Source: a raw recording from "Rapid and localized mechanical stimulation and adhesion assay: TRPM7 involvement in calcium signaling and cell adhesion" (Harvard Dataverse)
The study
The authors built a device that vibrates a soft gel beside a cell with a glass probe, and imaged calcium in human umbilical vein endothelial cells (HUVECs). One series of recordings varies the gel coating, to change adhesion; another compares TRPM7 siRNA with non-targeting siRNA.

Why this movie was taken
It is one of many single-field recordings, from the fully coated control group: 20 kPa polyacrylamide gel, crosslinker-activated and fully fibronectin-coated, no siRNA, 37 C. Left: DIC. Right: same field, YPet/ECFP ratio of the Cameleon calcium sensor (higher = more calcium), log colour scale: blue <=1.5, cyan 2.0, green 2.7, yellow 3.7, red >=5. Brightness follows sensor fluorescence; colour in dim areas is unreliable. 40x widefield; pixel size not recorded (about 0.4 µm, inferred). 19 unevenly spaced frames: every 30 s from 0 to 120 s, then 210, 214 and 218 s, every 10 s to 318 s, and 348 s. The stimulus (about 207 Hz, probe about 6 µm from the cell edge per the paper) falls in the unfilmed gap between frames 5 and 6 (120-210 s). The vibration is not filmed and the probe position is not logged. Fluorescence is smoothed and background-subtracted, without bleach or drift correction.

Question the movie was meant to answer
Does the calcium ratio in the cell differ before and after the stimulus and, if so, where and for how long?

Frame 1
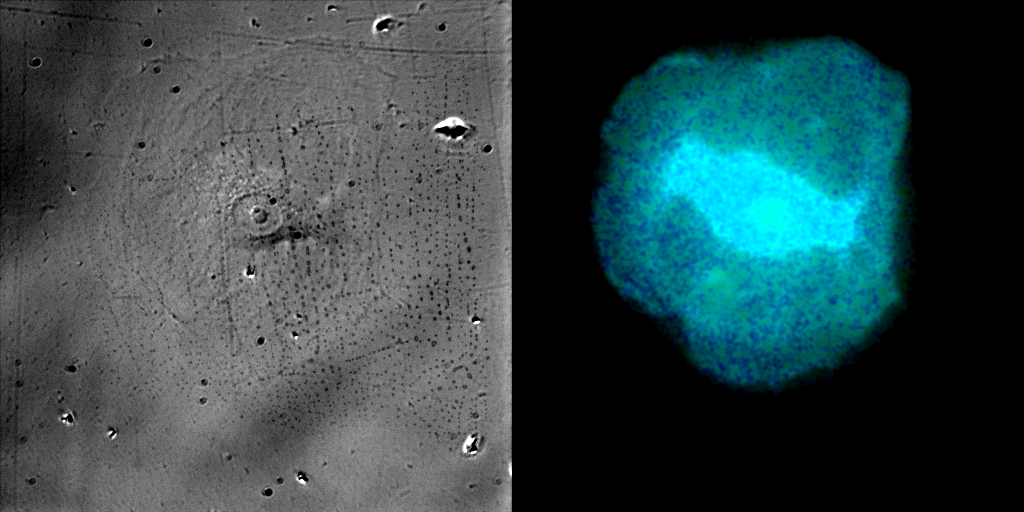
The system is a single human endothelial cell, spread thinly over a fibronectin-coated gel with no neighbour visibly touching it. DIC shows the nucleus with a prominent nucleolus and, beside it, granular cytoplasm that is probably rich in organelles. A broad, very flat lamella surrounds them.

In endothelial cells generally, integrins bind fibronectin and couple the gel to actin, so substrate movement can pull on the membrane and cytoskeleton. Calcium can then enter through channels, with TRPM7 the candidate tested in this study, or leave the endoplasmic reticulum through IP3 receptors. Pumps in the reticulum and plasma membrane keep resting cytosolic calcium near 100 nM and clear any rise. Cameleon reports this because calcium-bound calmodulin folds onto its partner peptide, increasing energy transfer from ECFP to YPet. The experiment asks whether vibrating the gel through these adhesions disturbs that balance.

The cell now looks to be at rest: the ratio sits near 2 or slightly below almost everywhere, with no hot spot at the edge or around the nucleus. The brighter band through the nucleus probably reflects more sensor in thicker cytoplasm rather than more calcium, and the mottling in the thin lamella is probably low-signal noise. One frame cannot show whether this baseline is steady; the next four test that.

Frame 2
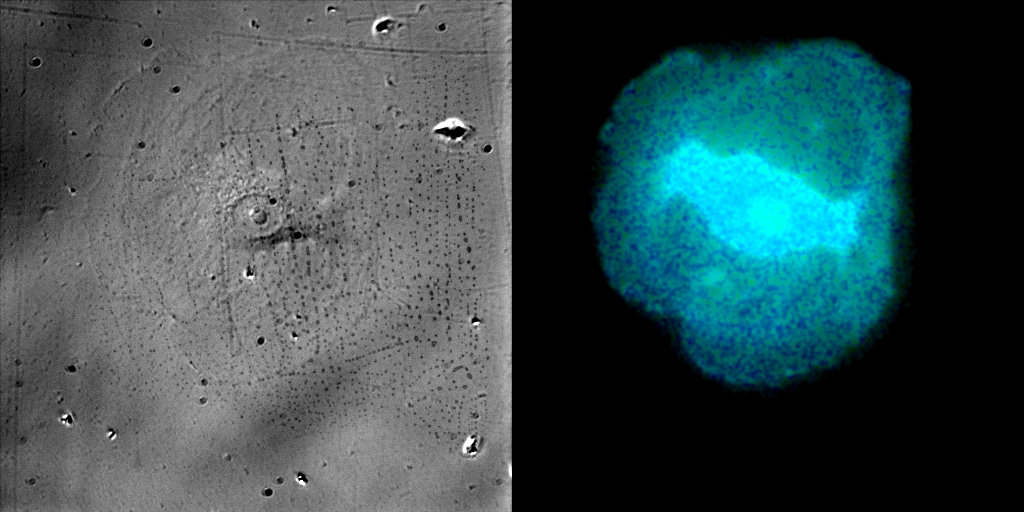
The cell is holding its calcium steady: influx and leak from stores are probably still balanced by pumping back into the reticulum and out across the plasma membrane. In this second baseline frame, at about 30 s by the acquisition schedule, the Cameleon ratio remains near 2 through the thick central cytoplasm. The lamella's mottling has reshuffled without forming a patch that grows or spreads, as noise would. No wave or sustained edge signal appears, although a brief spike between frames could be missed.

One refinement to the first note: the ratio is very slightly higher over the nucleus in both frames. Because it persists, it is not a new calcium event; it could reflect different sensor behaviour or optical background there.

DIC shows the nucleus and granular cytoplasm in place and the cell still broadly spread, so the adhesions have probably not changed much. Two matching frames support a quiet baseline but cannot exclude slow drift.

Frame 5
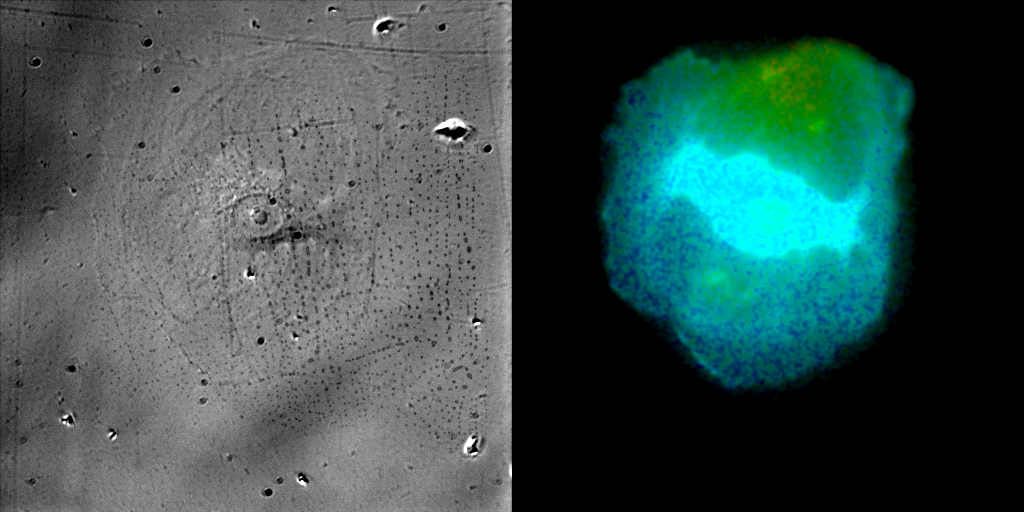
The cell has raised calcium in one sector of its lamella before being stimulated: by the acquisition schedule this is the last baseline frame, about 120 s. The Cameleon ratio there, barely lifted at 90 s, rises from about 2 to roughly 3 from the margin inward, then grades down toward the nucleus. The thick central cytoplasm changes little. A smaller patch at another margin reached about 2.4 at 90 s and has already faded, so clearance probably works within 30 s. A very faint spot in the opposite lamella comes and goes. The broad, smoothly graded patch is unlikely to be noise.

The likeliest source is spontaneous, IP3 receptor-driven release amplified by calcium itself; channel entry, perhaps through membrane tensed by the cell's own traction, is also possible. The probe is put in place only after imaging pauses, so it probably did not cause this. With 30 s sampling, a passing wave and a confined rise look alike.

The margin is also remodelling unstimulated. One flank has drawn in by about 3-4 µm (at the inferred pixel size), a ruffle-like fold flickered at another margin at 90 s, and a thin, sensor-bearing ridge now lies along the edge of the opposite lamella.

A local rise after vibration will therefore not by itself prove a response.

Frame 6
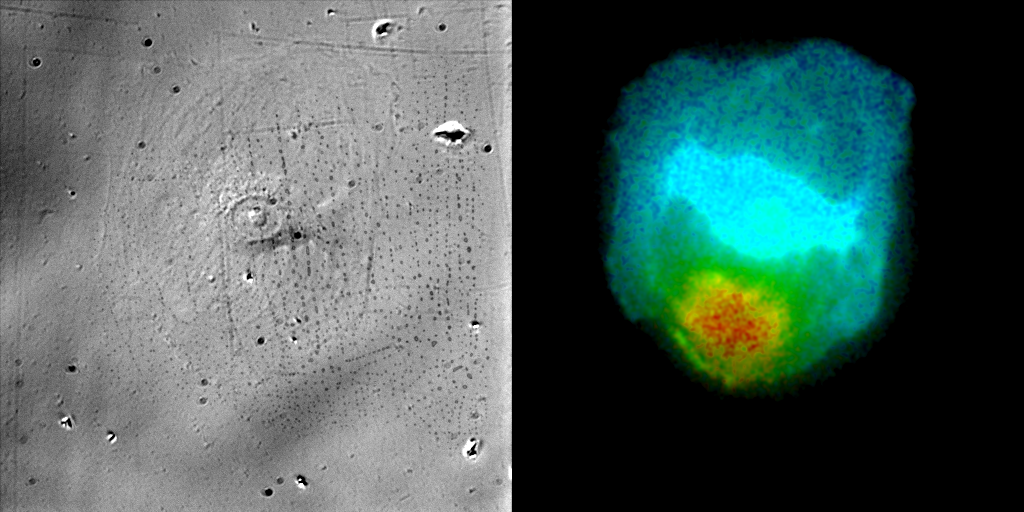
The cell now holds a strong calcium rise in the lamella on the opposite side of the nucleus from the pre-stimulus rise, so far limited to one sector. By the acquisition schedule this is about 210 s, the first frame after the vibration window; because imaging resumes at once after vibration, a response would be only seconds old. The Cameleon ratio peaks at about 4.2-4.4, some 20 µm inside the margin, and grades down to about 3.5 at the margin and to 2 at the thick central cytoplasm. The earlier sector has returned to about 2, so its calcium was cleared during the 90 s gap.

Channel entry through membrane strained at its adhesions, possibly via TRPM7, could start such a rise, and IP3 receptor release could amplify it. Thin lamella offers much membrane per volume, while buffers and pumps probably limit spread inward.

The peak exceeds any baseline event, which favours a response. However, a faint spot already lay within about 20 µm of this focus before stimulation, the probe's side is unknown, and onset was not filmed. Another spontaneous event remains possible.

Across the gap the flank that was drawing in has withdrawn a further 4 µm or so, and the ridge beside this rise has lengthened.

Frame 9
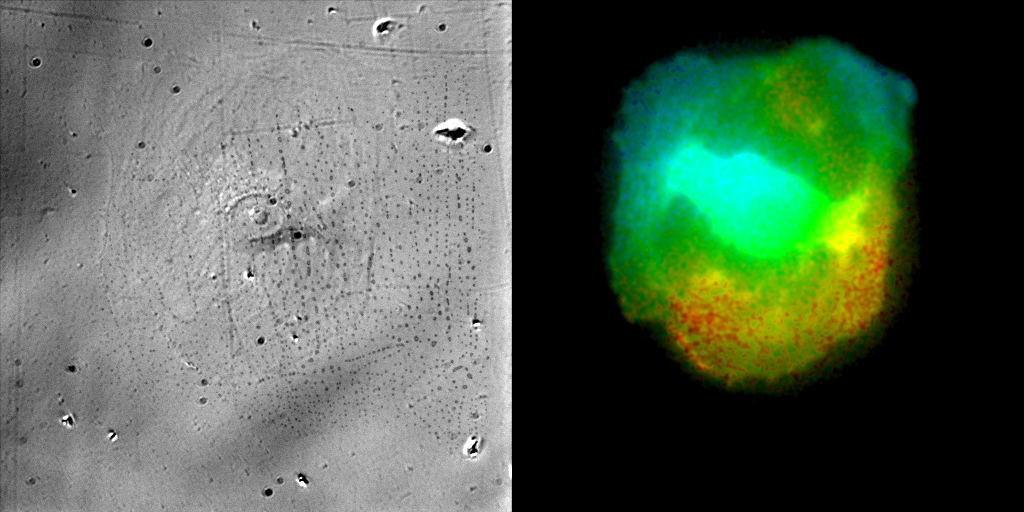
The cell is propagating its calcium rise as a wave through the lamella. By the schedule this interval is about 210 to 228 s. Within 4 s the area above a ratio of 3 more than doubles: high calcium fills the sector out to its margin and reaches the neighbouring flank, while the edge facing the nucleus advances only about 5 µm. On that flank the patch that flickered at 90 s lights up slightly ahead of the lamella leading to it and reaches about 4.2 by 218 s. By 228 s the ratio is also up to about 3.1 beyond the nucleus, in the sector active at 120 s, with a shallow dip between it and the flank; the opposite flank stays near 2.2.

Advancing about 40 µm in 4 s, roughly 10 µm/s at the inferred pixel size, and then peaking high far from the origin, suggests regeneration rather than diffusion: probably IP3 receptors re-triggered by calcium, with or without channel entry. Sites that fired singly before stimulation may be recruited as secondary foci.

The original site is already falling, consistent with pumping and receptor inactivation. The thick centre rises unevenly: its end beside the active flank reaches about 3.5 with that flank, while the nucleus reaches only 2.3. Calcium probably enters the nucleus through its pores.

Such a wave fits a mechanical trigger, but a spontaneous one remains possible.

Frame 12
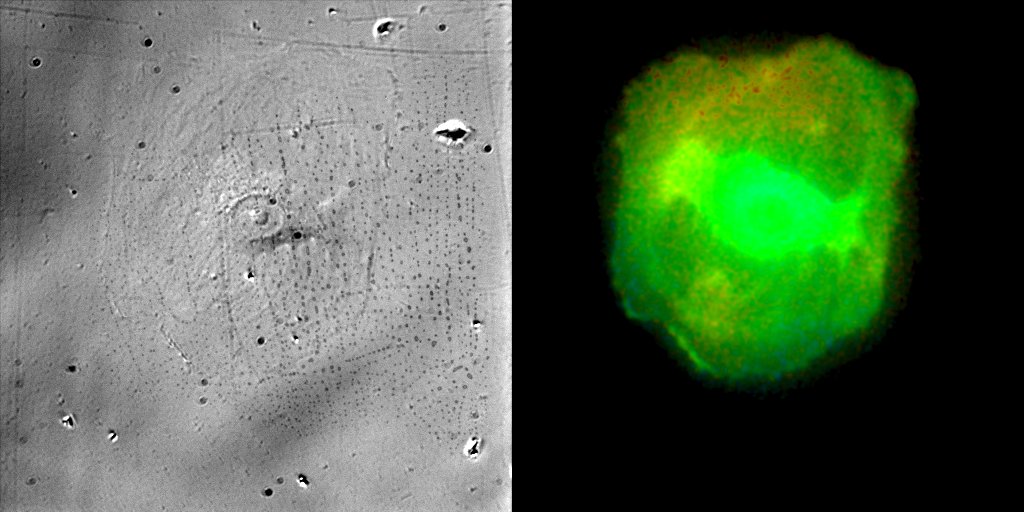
The cell has carried the wave into its far lamella and, by about 258 s on the schedule, is clearing calcium almost everywhere. The patch beyond the nucleus builds to about 4.0 at 238 s and 4.2 at 248 s and widens toward the quiet flank, where the ratio also rises, to about 3.3. Meanwhile the sector that fired first keeps falling, except for a plateau near 3.5 at its faint pre-stimulus spot. This staggered peaking fits successive regeneration, though a second focus is still possible.

The centre follows its surroundings. Its end beside the active flank peaks with that flank at 238 s, near 3.6; the other end reaches about 3.5 and the nucleus about 3.0 at 248 s. The nucleus probably fills from surrounding cytoplasm by diffusion through its pores. The fall by 258 s suggests that pumps now outpace release and entry, but most of the cell remains above baseline.

The ridge beside the early wave site, present before the wave, sharpens in DIC while its sensor signal changes little. Short folds appear at the neighbouring flank's corner and at the opposite margin. These are probably ruffles or small contractions. Calcium acting on actomyosin could strengthen them, but a similar fold formed at 90 s without a wave, so the edge also remodels on its own.

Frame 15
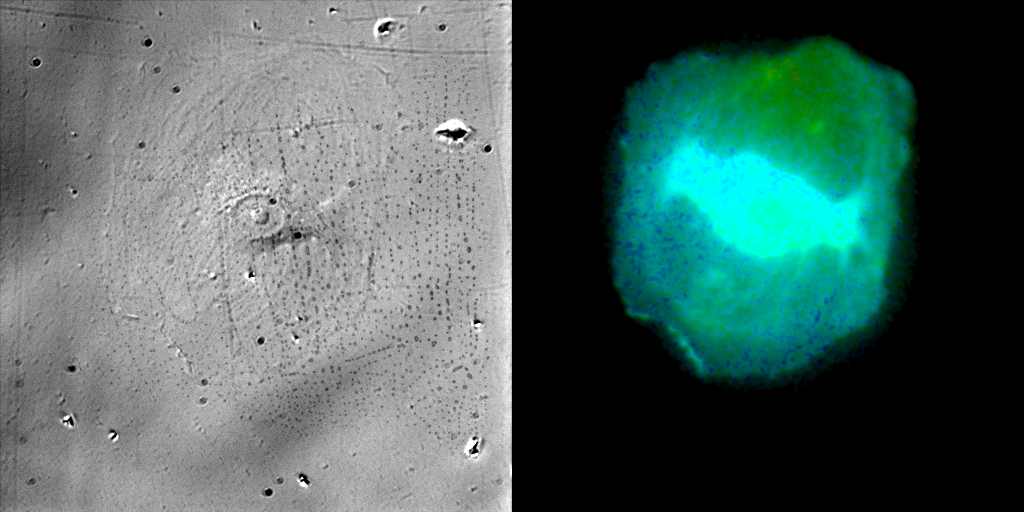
The cell is returning its calcium toward rest, with clearance now well ahead of release and entry from about 258 to 288 s on the schedule. Most of the lamella falls from roughly 3 or more to near 2, and the thick centre from about 2.6-3.1 to 2.0-2.1. Reticulum and plasma-membrane pumps probably do this, as IP3 receptors close.

Recovery is uneven. A focus in the sector that fired first stays raised until 278 s, at the site of its faint pre-stimulus spot. In the far lamella, the sector active at 120 s holds near 3 at 278 s while its surroundings fall, and one part of it climbs slightly, suggesting a small second release or continued local entry; it is still near 2.7 at 288 s. The cytoplasmic ends start above the nucleus and finish slightly below it. As a share of its own rise, the nucleus falls about as fast as they do, so calcium appears to exchange readily across the envelope, and the original nuclear offset is enough to explain the restored pattern.

The ridge beside the early wave site outlasts the calcium there, and folds at the far margin shift and shorten. Any calcium trigger for them therefore need not stay high; the edge may also be remodelling independently.

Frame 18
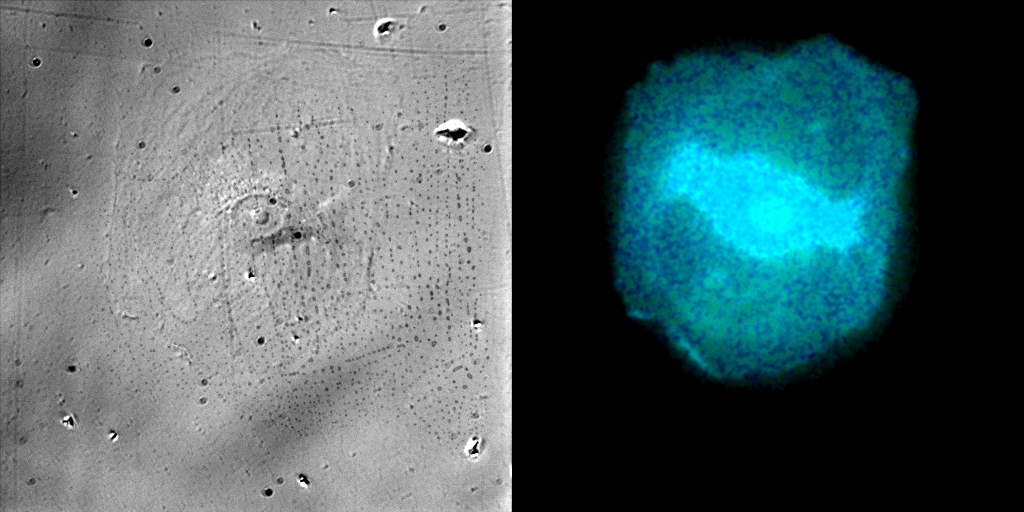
The cell has completed its recovery: over about 288 to 318 s on the schedule, pumping probably clears the remaining calcium and then just balances leak and entry. The last patch, in the far lamella, falls from about 2.7 to just above 2.2 by 298 s and merges with its surroundings by 308 s. That argues against sustained local entry and fits a small second release that ended. The next frame stays near or slightly below 2 with no new focus, so the episode lasted about 100 s from the first post-stimulus frame. Uncorrected bleaching could hide a small residual shift.

The nucleus again reads slightly above the cytoplasm, as before stimulation. Faint spots persist in both lamella sectors after recovery; they are probably local thickness or trapped sensor, rather than continuing release.

The ridge's DIC line breaks up and shortens while its sensor signal persists, and the fold at the opposite margin fades as a small one appears lower on that side. This looks like continuing ruffle turnover. The cell is still broadly spread but not unchanged: the flank that has been drawing in since the baseline now lies about 8-9 µm inside its starting position (at the inferred pixel size), although it barely moves during these 30 s.

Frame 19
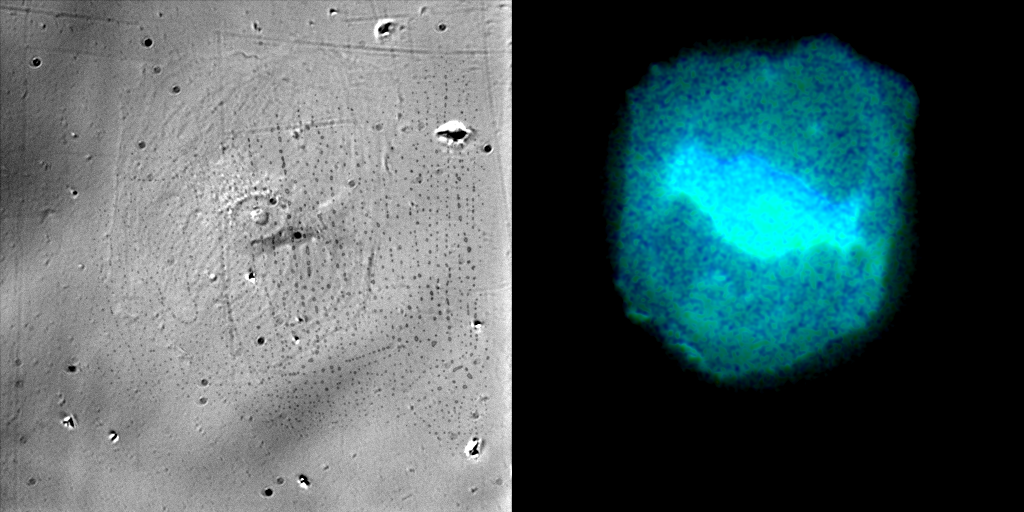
The cell is staying at rest: 30 s after recovery, on the schedule, pumping still appears to balance leak and entry. The Cameleon ratio remains near 2, and neither lamella sector that fired shows a new rise. The slightly higher rim along one side of the thick centre and lower rim along the other are probably a small misalignment of the YPet and ECFP images, since the margin folds show the same paired edges. The slight rise over the nucleus is too small to separate from that or from drift.

The ridge beside the early wave site dims and its DIC line almost disappears, supporting reversible folding of the edge. Withdrawal has not reversed: one flank lies about 9-10 µm inside its starting position (at the inferred pixel size), and the margin of the early wave sector has drawn in by 3-4 µm since the wave. Most of the flank's movement came before the first post-stimulus frame, so the calcium wave cannot be its main cause.

Overall, calcium differs after the stimulus: a strong lamellar wave reaches the whole cell, then clears in about 100 s. Its size and timing favour a mechanical response, but the weaker spontaneous rises beforehand and unfilmed onset leave cause unproven. This cell alone cannot separate TRPM7 entry from store release.

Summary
A single endothelial cell on fibronectin balances calcium leak and entry against pumping. Its Cameleon ratio rests near 2. Before vibration a margin patch flickers to about 2.4 at 90 s, and by 120 s (schedule time; label 77 s) one lamella sector has risen to about 3. Both have cleared by 210 s, when the opposite lamella reaches about 4.2-4.4. A wave then spreads along that side at roughly 10 µm/s (inferred pixel size), appears beyond the nucleus by 228 s, and peaks there at about 4.2 around 248 s. The thick centre follows its surroundings: the end beside the active flank peaks with it near 3.6, and the nucleus reaches about 3. That speed and staggered peaking suggest regenerative release, probably through IP3 receptors, perhaps started or fed by channel entry. In the group's earlier HUVEC work with a similar device, EGTA abolished most responses, while thapsigargin or a phospholipase C inhibitor left mainly local ones [PMC3203865], so entry followed by store release is the likeliest sequence. Pumping probably clears most calcium by 288 s. One patch lingers, and the cell is at rest by 308-318 s and stays so at 348 s.

The edge remodels throughout. One flank draws inward by about 9-10 µm, most of it before the first post-stimulus frame. Folds come and go, including one at 90 s, and a ridge beside the future wave site is present by 120 s.

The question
The movie answers this partly. Calcium clearly differs after the stimulus: frames 6-11 (labels 97-193 s; schedule 210-248 s) show a rise from about 2 to as much as 4.5, strongest in the lamella on both sides of the nucleus and weaker over the nucleus. Frame 12 (label 213 s, schedule 258 s) is already falling. Calcium had cleared within about 100 s of the first post-stimulus frame. Onset was unfilmed, but the first frame shows only one sector raised and imaging resumes at once after vibration, so little of a triggered response was probably missed. Frames 17-19 are back at baseline.

Cause is less clear. Frames 4 and 5 show weaker spontaneous rises, and probe side is unlogged. Three other fully coated cells each also show a strong one-sided rise in their first frame after the gap, which makes vibration the favoured trigger. Two of them also show a brief local rise away from the stimulus, one before it and one more than two minutes after, so spontaneous events are part of the background. This control cell cannot test adhesion or TRPM7.

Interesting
1. Sites active before vibration fire again. The 90 s patch and the 120 s sector (label 77 s) become wave foci, and the 120 s sector stays raised last. A faint pre-stimulus spot, about 20 µm from the wave's first focus, is where calcium lingers in that lamella; it is also rich in sensor, so its faint baseline signal is uncertain. In HeLa cells, local release recurs at a few immobile IP3 receptor clusters tethered to actin [PMC8302619], so these may be favoured sites. The overlap is clear, its meaning a guess. Long unstimulated recordings, then IP3 receptor block or calcium-free medium, would test whether they are favoured and what feeds them.

2. The nucleus peaks later and lower than the lamella, but then clears as fast as nearby cytoplasm. Thin cytoplasm may rise more because it has more membrane per volume, with the nucleus filling through pores. Rapid exchange fits HeLa work in which nuclear and cytosolic calcium stay in equilibrium [PMC8467696]. I am confident of the difference, less of the cause, since widefield averages through depth. Confocal imaging with nuclear and cytosolic sensors would test it.

3. The ridge precedes the main wave, sharpens in DIC during it and fades after recovery. Local edge tension could favour calcium release, or calcium could strengthen contraction already under way. Because a fold at 90 s and most of the flank's withdrawal preceded the wave, coincidence is quite possible; confidence is low. Imaging actin and traction with calcium, with and without BAPTA or myosin inhibition, would separate these.

